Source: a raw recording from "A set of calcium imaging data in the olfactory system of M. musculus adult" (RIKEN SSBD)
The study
Two-photon calcium imaging of the olfactory system in living adult mice, comparing activity during nasal airflow (natural breathing, artificial sniffing or continuous flow) and during odors at several dilutions. Most recordings are narrow strips scanned at about 28 Hz to follow single sniff cycles.

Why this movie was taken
It is one trial of a concentration series with benzaldehyde and valeraldehyde, here benzaldehyde 1:8100 (odor and dilution inferred from the file label). The mouse is tracheotomized, with artificial sniffing, one cycle per 0.6 s (inferred). GCaMP3, brighter when calcium rises, reports mitral/tufted cells of the olfactory bulb (dendrites in glomeruli, inferred). Both panels show the same 509 x 24 µm strip. Top: gray fluorescence, lightly smoothed. Bottom: dF/F against the mean of 48-53 s, 4 µm blur: black no change, red +30%, yellow +80%, white +150% or more, blue -25%, cyan -50%. There are 207 frames, 0.106 s apart, each the mean of 3 scans, covering 48.0-69.8 s of a 73 s recording. Stimulus and sniff times are not recorded; odor onset at about 55 s (near frame 67) is inferred from other trials of the series. Motion and bleaching are uncorrected, and detector offset is not subtracted.

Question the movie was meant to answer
Does fluorescence in the strip change around the presumed odor time or with the sniff cycle, and if so where, when and in which direction?

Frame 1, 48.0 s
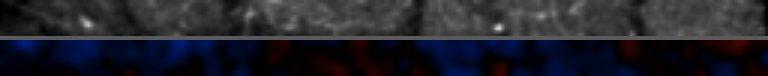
The mitral and tufted cells of the olfactory bulb are being filmed where their apical dendrites branch inside glomeruli. Each glomerulus collects axons from nose neurons that share one odorant receptor, and glutamate released by those axons depolarizes the dendrites and lets calcium in, which GCaMP3 reports. The strip crosses about four broad patches of finely textured neuropil, roughly 70 to 140 µm wide with darker gaps between them, a size that fits glomeruli. The few compact bright spots are probably thick dendrites cut across or small cell bodies.

In other work, airflow alone drives some nose neurons, partly through their mechanical sensitivity, so glomeruli can follow the sniff cycle without odor. Here a pump draws air through the nose every 0.6 s, and a weak dose of benzaldehyde should arrive near 55 s. The trial asks which glomeruli that dose excites or suppresses on top of the airflow rhythm.

For now the bulb is in its pre-odor state. Calcium sits slightly below its baseline mean in the first and third patches and near or slightly above it in the second and last, with no strongly active glomerulus. These small differences could reflect sniff phase, spontaneous activity, slight tissue movement or noise, and one frame cannot separate them.

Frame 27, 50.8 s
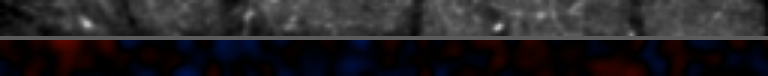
Mitral and tufted dendrites stay at resting calcium, but two territories rise and fall together at the sniff rate: the neuropil around the compact bright spot, ahead of the first patch, and the far half of the third patch. Both crest near 48.2, 49.4, 50.0 and 50.6 s and sink between, near 48.6, 49.1, 49.8 and 50.3 s, and both are close to baseline by 50.8 s. The near half and the first patch swing weakly in the same phase, and the second patch leans about 1% the other way.

The swings reach only about 5 to 9% either side of baseline and repeat every 0.6 s. Airflow-driven nerve input may therefore be pacing some glomeruli, and in other work airflow drives roughly half of them (PMC13116878). The shared phase is a caution, because slight tissue movement with the pump would also make distant places swing together. Bright spots and dark gaps hold their places, so no large shift occurred.

The near half of the third patch follows its neighbour only loosely, so what I called one patch may be two glomeruli.

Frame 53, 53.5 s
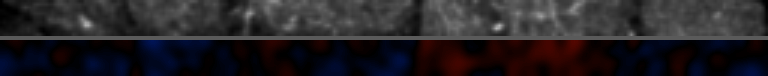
The mitral and tufted dendrites are still in their pre-odor rhythm. In the far half of the third patch, calcium crests near 51.2, 51.8, 52.4, 53.0 and 53.6 s and dips between, never more than about 6% from baseline. One crest for every 0.6 s cycle makes a slower rhythm unlikely and leaves two explanations, airflow-paced nerve input or pump-linked tissue movement.

The tissue around the far-end bright spot crests within about 0.1 s of the far half, although its mean sinks to about 5% below baseline near 53 s. Two places this far apart moving so closely in phase fit a shared cause, either one airflow phase or one tissue movement, better than separate inputs with their own timing.

The near half of the third patch joins with about half the swing. Loose following is compatible with two neighbouring glomeruli, so that question stays open. The second patch is nearly flat and slightly opposite, which a brightness change of the whole strip would not produce.

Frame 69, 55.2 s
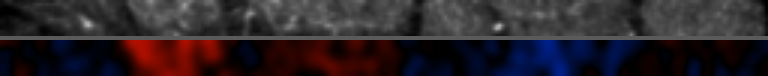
The mitral and tufted dendrites of the first patch have probably begun responding to benzaldehyde. Their calcium is still slightly below baseline at 55.1 s, then stands about 16% above it across nearly the whole patch at 55.2 s. A jump within about 0.1 s that respects the patch borders fits one glomerulus whose receptor neurons have just released glutamate, and the timing matches the presumed onset near 55 s. This patch swung only about 2% with the sniff cycle before, so airflow alone is a weaker explanation, but later cycles must confirm it. The second patch rises by about 5%.

The half of the third patch nearer the last patch falls about 6% below baseline. This is where its 0.6 s rhythm puts the next trough, and earlier troughs were as deep, so no added inhibition is needed to explain it.

Just before, the tissue around the far-end bright spot was raised at 54.3 and 54.8 s, about one sniff cycle apart, and near or below baseline between, so its pump-rate rhythm goes on. The dendrites and gaps hold their places, making a large tissue shift unlikely.

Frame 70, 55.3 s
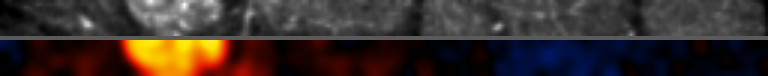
The mitral and tufted dendrites of the first patch are now strongly excited: their GCaMP3 signal climbs from about a fifth above baseline to roughly 60 to 80% above it in about 0.1 s. This far exceeds any earlier rhythmic swing, so it makes the odor response suggested in the last note much more convincing, although the onset time remains inferred.

The active neuropil ends at a sharp, rounded border, as expected of a single glomerulus. Sister cells there share the same receptor-neuron input, and in other work they also excite each other through gap junctions and spilled glutamate, which probably helps the whole tuft rise together. Dendrites inside brighten in place, which argues against movement. Less responsive spots within it may hold fewer labelled dendrites.

The second patch rises only faintly, and the last stays near baseline. The far half of the third patch remains slightly low but no deeper, so this strong neighbour has not visibly added inhibition there yet.

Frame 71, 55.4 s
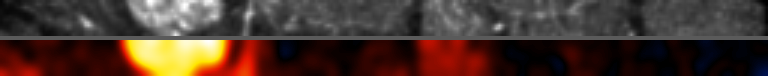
The mitral and tufted dendrites of the first patch keep gaining calcium, reaching roughly 100 to 130% above baseline, but the step is slightly smaller than the one before it. The nerve volley may already be easing, because GCaMP3 lags the calcium that drives it.

Two more territories now join. The near half of the third patch goes from baseline to about 18% above it within 0.1 s, filling the neuropil up to the dark gap beside the second patch, and the far-end neuropil goes from baseline to about 15% in the same step. Both exceed their earlier rhythm of a few percent, so they are probably odor responses. The far half of the third patch only recovers from its dip to about baseline, which revives the idea that the patch is two glomeruli with separate inputs.

The thin process beside the first patch climbs too, from 12 to about 28%. It may be a dendrite of the active glomerulus. Out-of-focus light is less likely: in a trial of this series with valeraldehyde 1:8100, the same glomerulus reaches about 125% while the process stays below 15%.

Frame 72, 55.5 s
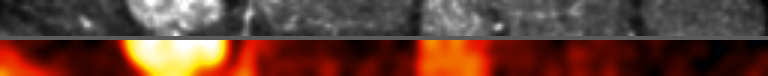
The mitral and tufted dendrites of a second glomerulus, the near half of the third patch, are now clearly excited: their calcium climbs from about a fifth to roughly half above baseline in 0.1 s. This exceeds its earlier rhythmic swings, so it is probably a benzaldehyde response. The rise stops at a steep edge mid-patch, while the far half stays about 10% above baseline. I now read the third patch as two glomeruli with separate nerve inputs.

This glomerulus trails the first by about 0.2 s. Slower odor arrival in its part of the nose could explain that, as could a receptor with lower benzaldehyde affinity recruiting its axons later in the same inhalation. The lag shrinks little when benzaldehyde is stronger (about 0.2 s at 1:2700 and 1:100 in the same series), which makes low affinity the weaker explanation.

The first glomerulus gains only a little more, nearing its peak for this sniff. The far-end neuropil strengthens to nearly 40%, mostly at its edge, and is now a likely third responder. The second patch and the far half also lift to about 10%, as weak input or scattered light, and no suppression is evident.

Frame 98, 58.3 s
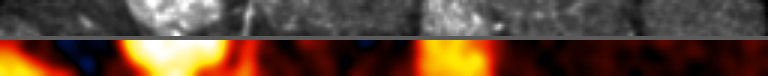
The benzaldehyde response has become sustained across several sniffs in three territories. The next inhalation lifts the first glomerulus's mitral and tufted dendrites to about 150% above baseline or more by 55.9 s, the display ceiling. The near half of the third patch reaches about 110% at 56.0 s, and the far-end neuropil nearly the same by 56.7 s before declining to about 75%, so it is now a convincing third responder.

Calcium in the first glomerulus and the near half is locked to the sniff. The first glomerulus crests near 56.5, 57.1, 57.7 and 58.4 s and sags to about 100 to 125% between; the near half swings between about 60 and 90% with it. Each inhalation probably renews nerve input before calcium and GCaMP3 can decay.

The second patch responds too, but only briefly: it climbs to about 20% across its whole width at 55.7 s and falls to about 6% by 57 s. The first glomerulus stays at its plateau meanwhile, so scattered light cannot explain the fall; quickly adapting input or growing inhibition could. The far half also steps up to 16% at 55.6 s, above any earlier swing, then swings at the sniff rate around about 8%. The tissue around the far-end bright spot keeps its small rhythm, falling slightly below baseline in places.

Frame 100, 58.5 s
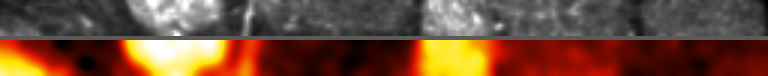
A fresh inhalation is now driving the responding glomeruli together, and the far half of the third patch joins them. Its mitral and tufted dendrites go from about 4% above baseline at 58.3 s to about 17% by 58.5 s, climbing in both steps across the whole territory. A rise of 13 points exceeds its pre-odor swings of about 8 to 10 points from trough to crest, and it rides on a mean slightly above baseline. A weak, sniff-locked benzaldehyde response therefore probably adds to, or replaces, the earlier rhythm. The territory can respond to this odor: it exceeds 80% in the 1:100 trial of the same series.

The near half gains about as much, from about 70 to 86%, and the far-end neuropil rises from about 72 to 89%, so the inhalation reaches all three. The first glomerulus crests just before, near 140%, with part of its neuropil at the display ceiling.

The last patch lifts by only a few points and the second stays flat near 6%, so the change is not a uniform brightening. The tissue by the far-end bright spot returns to slightly above baseline, so any inhibition there is brief.

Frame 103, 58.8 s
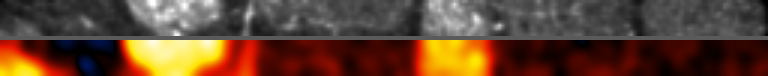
The mitral and tufted dendrites pass through the trough between two sniffs. In the far half of the third patch, calcium falls from 17% above baseline to about 7% in 0.3 s, so the rise and fall together took roughly one 0.6 s cycle. It does not quite return to baseline, which fits a weak sniff-locked odor response at least as well as airflow pacing alone.

The three strong responders sag too, but only partly: the first glomerulus drops to about 93% at 58.7 s, the near half of the third patch to about 64% and the far-end neuropil to about 68%. Their nerve input has probably paused while residual calcium and slow GCaMP3 keep them high. By 58.8 s the first glomerulus has already turned up to about 115%, ahead of the others, as it was at odor onset, so the next inhalation has reached it.

The second patch lifts from about 6 to 11%, which argues against uniform dimming. The compact far-end spot and parts of the tissue around it fall below baseline again. Recurring inhibition could do this, but so could a small focus shift.

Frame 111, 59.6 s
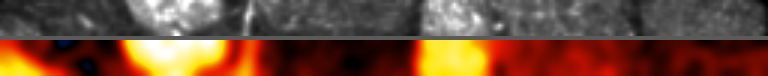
The benzaldehyde response keeps its sniff rhythm on top of its plateau. Calcium in the first glomerulus's mitral and tufted dendrites crests near 137% above baseline at 58.9 to 59.0 s, sags to about 93% by 59.3 s, then jumps again to about 136% by 59.5 s, one 0.6 s cycle later. The fast rise and slower fall fit a brief nerve volley per inhalation followed by slow calcium and GCaMP3 decay. The near half of the third patch (about 70 to 90%) and the far-end neuropil (about 60 to 77%) follow closely.

The far half of the third patch crests slightly later, at 59.1 s with about 17%, and is back near 20% by 59.6 s. Its trough between, about 11%, is higher than the one before, so a slow elevation is building beneath the sniff-locked swings. The second patch leans the opposite way, and with the far half's lag, shared movement is a poor explanation for the whole pattern.

Tissue around the far-end bright spot is lowest at 59.3 s, when its neighbours are lowest. This weakens my inhibition idea: a pump-linked focus shift seems likelier, although delayed inhibition remains possible.

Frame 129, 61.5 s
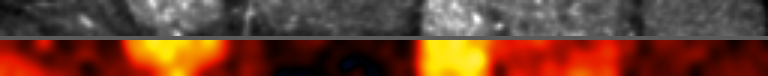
The strongest benzaldehyde-driven input is ending. Calcium in the first glomerulus's mitral and tufted dendrites crests near 130% at 59.5, 60.2 and 60.8 s and sags to about 85 to 90% between, one sniff cycle apart. The next inhalation lifts it to only about 105% at 61.2 s, and it then falls to about 68% by 61.5 s. The far-end neuropil loses its response alongside, to about 33%, and the thin process drops to about 15%. The process falls proportionally more than the glomerulus, so its signal is not simply scattered light.

Tissue at the far-end bright spot still rebounds on schedule, so the pump is probably still cycling and odor has likely left the nose. Sniff-locked responses in the other trials of this series also break off near 61.5 s, which makes adaptation a weaker explanation.

The near half of the third patch has climbed instead, reaching 107% at 61.2 s, and still stands near 82% at 61.5 s, perhaps because its input ends later or decays more slowly. Its far half has risen steadily to about 30%: a slow odor response or release from inhibition could lift it.

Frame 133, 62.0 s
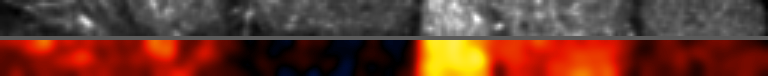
Nerve input to the first glomerulus has largely stopped. Its mitral and tufted dendrites lose calcium steadily, from about 68% to about 27% above baseline in less than 0.5 s, with no new crest. This smooth fall, with a time constant near 0.6 s, fits calcium clearance plus slow GCaMP3 decay.

The near half of the third patch stays near 80% without sagging. The same indicator has more than halved next door, so slow GCaMP3 decay alone is a poor explanation. Its dendrites probably still receive drive, perhaps from odor lingering on sensitive receptors or persistent local excitation, for the moment without an obvious sniff rhythm. The far half holds 30 to 33%, strengthening the case for a slow, late response.

Tissue around the far-end bright spot dips at 61.7 to 61.8 s, then rises to about 23% by 62.0 s, again on sniff timing. The spot itself brightens and sharpens, so pump-linked focus change may contribute alongside airflow input. The second patch is back at baseline.

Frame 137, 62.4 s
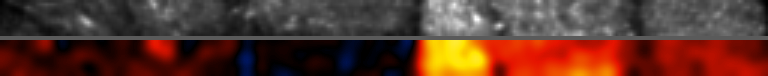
The first glomerulus is still recovering without renewed nerve input: calcium in its mitral and tufted dendrites drains from about 27% to about 11% above baseline, with no crest for a second sniff cycle. Only one small spot stays near 30%, perhaps a dendrite that clears calcium more slowly. The thin process beside it has slipped slightly below baseline.

Tissue around the far-end bright spot falls from about 23% to near baseline by 62.3 s, roughly one sniff cycle after its last trough, so the pump is probably still running. Airflow input and focus change remain hard to separate there.

The near half of the third patch begins to decline, from about 82 to 73%, far more slowly than the first glomerulus did, so lasting drive rather than indicator decay probably holds it up. Its far half stays at 30 to 35%, with little sniff modulation.

Dendrites in the last patch climb from about 12% to nearly 20%. This could be a weak late response or one phase of an airflow rhythm, although before odor this patch hardly followed the sniff; further cycles must decide. The second patch stays at baseline, so this is not general brightening.

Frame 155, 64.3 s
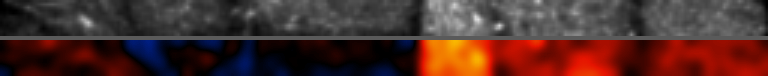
The mitral and tufted dendrites in the near half of the third patch are again sniff-driven, so their drive is not rhythm-free. Their calcium sags to about 62% above baseline at 62.8 s, crests near 76% at 63.0 and 63.6 s with a sag to 63% between, and makes only a shoulder near 61% at 64.1 to 64.2 s before falling to about 52% by 64.3 s. This resembles the first glomerulus at 61.5 s, so nerve input is failing here nearly 3 s later, perhaps because odor lingers on a more sensitive receptor. In the 1:2700 trial of this series the same territory outlasts the first glomerulus by about 4 s, but with valeraldehyde 1:8100 it does not, which favours lingering benzaldehyde.

The last patch swings between about 11 and 22%, cresting with the near half. Before odor its swing was about 1%, so this rhythm has grown with the odor and is not simply the resting airflow rhythm. The far half holds 30 to 35%, then drops to about 22% by 64.3 s.

The first glomerulus has recovered: its lingering spot fades by 63.3 s, and its far border sinks about 5 to 10% below baseline. Inhibition after the response could cause this, but so could slow tissue drift.

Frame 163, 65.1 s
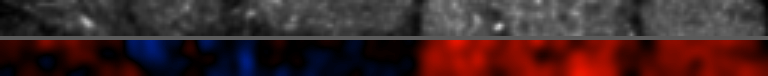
The near half of the third patch is losing its odor drive, as suspected at the last note. Calcium in its mitral and tufted dendrites falls from about 52% to just under 40% above baseline by 64.4 s, pauses until 64.7 s, then drops to about 20% by 65.1 s. The pause probably reflects one weak inhalation-driven volley that only offsets calcium clearance and GCaMP3 decay.

The last patch crests during that pause, going from about 12% at 64.4 s to 25% at 64.7 s and back to about 13% by 65.1 s. This continues its sniff-spaced series, and the volley it shares with the near half suggests that both still sense a trace of odor in the inhaled air. Tissue around the far-end bright spot reaches its low then, so uniform brightening is unlikely, although tissue movement remains possible.

The far half of the third patch gains only slightly at that crest, to 27%, and eases to about 17% by 65.1 s, so its slow response now stands level with its neighbour's failing drive. The first patch's far border remains below baseline without following the sniff cycle, which fits slow drift or lasting inhibition.

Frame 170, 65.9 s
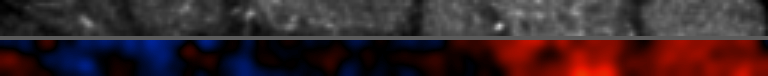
The near half of the third patch has finished its odor response. Calcium in its mitral and tufted dendrites makes one last small crest, about 23% over baseline at 65.3 s, then falls to about 7% by 65.6 s and nearly to baseline by 65.9 s. It shows no upturn when the last patch turns up again at 65.8 to 65.9 s. Its swing before odor was only about 2%, so a missing crest during this decay says little about inhibition.

Dendrites in the last patch crest again near 65.4 s at about 23%, dip to about 12% at 65.7 s and rise again, extending the crest of 64.7 s at sniff spacing. Sniff-locked input is therefore convincing there, whether carried by airflow or by traces of odor. The far half swings in step between about 17 and 24%, so its slow elevation persists, strongest in one small area.

Tissue around the far-end bright spot peaks at 65.6 to 65.7 s, nearly opposite to these, through a different airflow phase or pump-linked movement.

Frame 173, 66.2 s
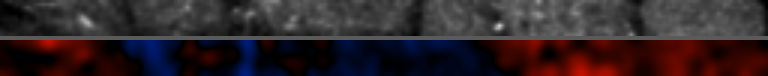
Sniff-paced input continues in the last patch, while the near half of the third patch slips just under its resting level. Calcium in the last patch's mitral and tufted dendrites crests at about 18% above baseline at 66.0 s and falls to about 8% by 66.2 s. Crests near 64.7, 65.4 and 66.0 s now make three in a row at sniff spacing. This fall is fast for GCaMP3, so pump-linked focus change may add to it.

The far half falls alongside, from about 18 to 10%, and keeps about 15% in its small persistent area, so its slow elevation is fading.

The near half misses this crest and ends about 3% below baseline, as does the adjoining end of the second patch. Mild inhibition or a rhythm trough could explain this, but the dip is close to noise.

Tissue around the far-end bright spot rises to about 6% as the others fall, preserving its opposite phase. Before odor the far half swung in phase with that tissue, so its present rhythm is not the earlier one carried on.

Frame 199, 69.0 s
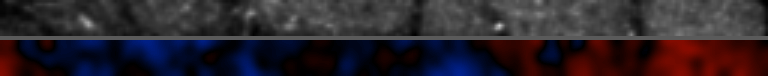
The near half of the third patch has sunk below its resting level after its odor drive. Calcium in its mitral and tufted dendrites is at baseline at 66.6 s, then stays about 6 to 8% below it by 68.0 to 69.0 s. Such a lasting dip makes a mere rhythm trough less likely; it could reflect inhibition, adapted receptor axons that release less glutamate to airflow, or slow drift. A dip of similar size ends the 1:2700 trial, so it may follow strong drive. Uniform bleaching is unlikely, since the second patch stays near baseline and the last patch above it.

The far half's slow elevation is fading, from about 15% at 66.6 s to about 5% by 68.0 s, and its small persistent area dims from about 25 to 10%.

Last-patch dendrites crest about every 0.6 s, at 24% near 66.5 s, 17% at 67.1 s, 16% at 67.7 s, 15% at 68.3 s and 11% at 69.0 s, with troughs of 6 to 9%. The sniff-paced input continues but weakens.

Tissue around the far-end bright spot remains mostly opposite, raised at 68.0 s and low at 69.0 s. The spot brightens along with it, so pump-linked focus change remains likely.

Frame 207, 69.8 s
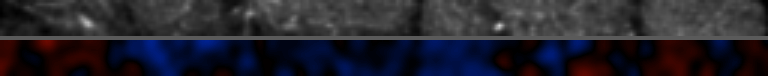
The bulb ends the movie with small sniff-paced swings that are still weakening. Calcium in the last patch's mitral and tufted dendrites falls from about 11% above baseline to 3% by 69.3 s, crests near 10% at 69.5 s and sinks to about 2% by 69.8 s. The 0.6 s cycle is intact, but this crest is less than half of the one at 66.5 s, as expected if a waning odor trace or adapting input drives it.

The far half of the third patch swings in step, between about -2 and 5%, so its slow elevation is almost gone. The near half stays about 5 to 7% below baseline through the whole cycle with little crest, as does most of the first patch, down to about 10% at its far border. Lasting inhibition or adapted receptor axons could hold them down, but slow drift remains possible.

Tissue around the far-end bright spot runs opposite, raised at 69.2 and 69.8 s and low at 69.5 s, when the spot itself dims. Pump-linked focus change may therefore contribute to these small, rapid swings, though it cannot easily explain the much larger odor responses.

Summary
Receptor neurons sharing one odorant receptor converge on a glomerulus, where their glutamate depolarizes mitral and tufted dendrites and GCaMP3 reports the calcium that enters. From 48 to 55.1 s, fluorescence shows only small swings, mostly below 10%, at the 0.6 s sniff cycle.

At 55.2 s the first patch, probably one glomerulus, begins responding, presumably to benzaldehyde, and reaches the display ceiling of about 150% by 55.9 s. The near half of the third patch and the far-end neuropil follow about 0.2 s later and each reach about 110%. The second patch responds only briefly, to about 20% at 55.7 s. Each inhalation probably renews nerve input before calcium and GCaMP3 decay, so sniff-spaced crests ride on a plateau.

The first glomerulus and far-end neuropil lose their drive after 61.2 s, whereas the near half stays sniff-driven until about 64 s and returns to baseline by 65.9 s. The far half rises slowly to about 35% at 62.5 s, and the last patch swings between about 10 and 25% near 64.7 s; both then fade. By 69.8 s only small sniff-paced swings remain, with the first patch and the near half slightly below baseline.

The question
Largely answered for this trial. Fluorescence rises at the presumed odor time: first in the first patch (55.2 s), then in the near half and far-end neuropil (55.4 s), then weakly in the second patch, far half and last patch (55.5 to 55.7 s). The far half and last patch gain more, later.

The sniff cycle is visible throughout. During odor it swings the first glomerulus by about 40 points (crests at 59.5, 60.2 and 60.8 s). Before odor it is about 4 to 5% either side in the far half and the tissue by the far-end bright spot. Those two move together (r = 0.88), so airflow input and pump-linked movement cannot be separated there. Without sniff times, absolute phase cannot be assigned.

Decreases are weak: the late dip of 5 to 10% could be inhibition, adaptation or drift. Other trials of the series bear on specificity: valeraldehyde 1:8100 also drives the first patch and near half, but not the far-end neuropil. One trial per dilution cannot establish reliability.

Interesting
1. The near half of the third patch outlasts the first glomerulus by nearly 3 s, although it starts later. At benzaldehyde 1:2700 it outlasts it by about 4 s, but with valeraldehyde 1:8100 it does not. This fits benzaldehyde lingering on a sensitive receptor, though persistent local excitation is possible. At 1:100 both territories instead collapse within about 2 to 3 s of onset. In other work, glutamate input adapts more at higher concentration, and some glomeruli show slow decay after odor offset (PMC8059884). Imaging receptor axons with measured odor offset would test this.

2. The far half's rhythm reverses. Before odor it swings in phase with the tissue by the far-end spot; after odor it swings against it, in step with the last patch. The same reversal occurs at benzaldehyde 1:2700, but not with valeraldehyde 1:8100. I am fairly sure of the reversal, less of its cause: a weak odor trace may replace airflow input or outweigh movement. Repeated clean-air and odor trials with recorded sniffs would separate these.

3. The last patch hardly follows the sniff before odor (about 1% either side) but swings about 4.5% after odor has probably gone. Valeraldehyde 1:8100 leaves it at about 1%, while benzaldehyde 1:100 drives it to about 60%. Its late rhythm is therefore probably weak benzaldehyde input rather than airflow alone. A calcium-insensitive reference and longer clean-air washout would test this.

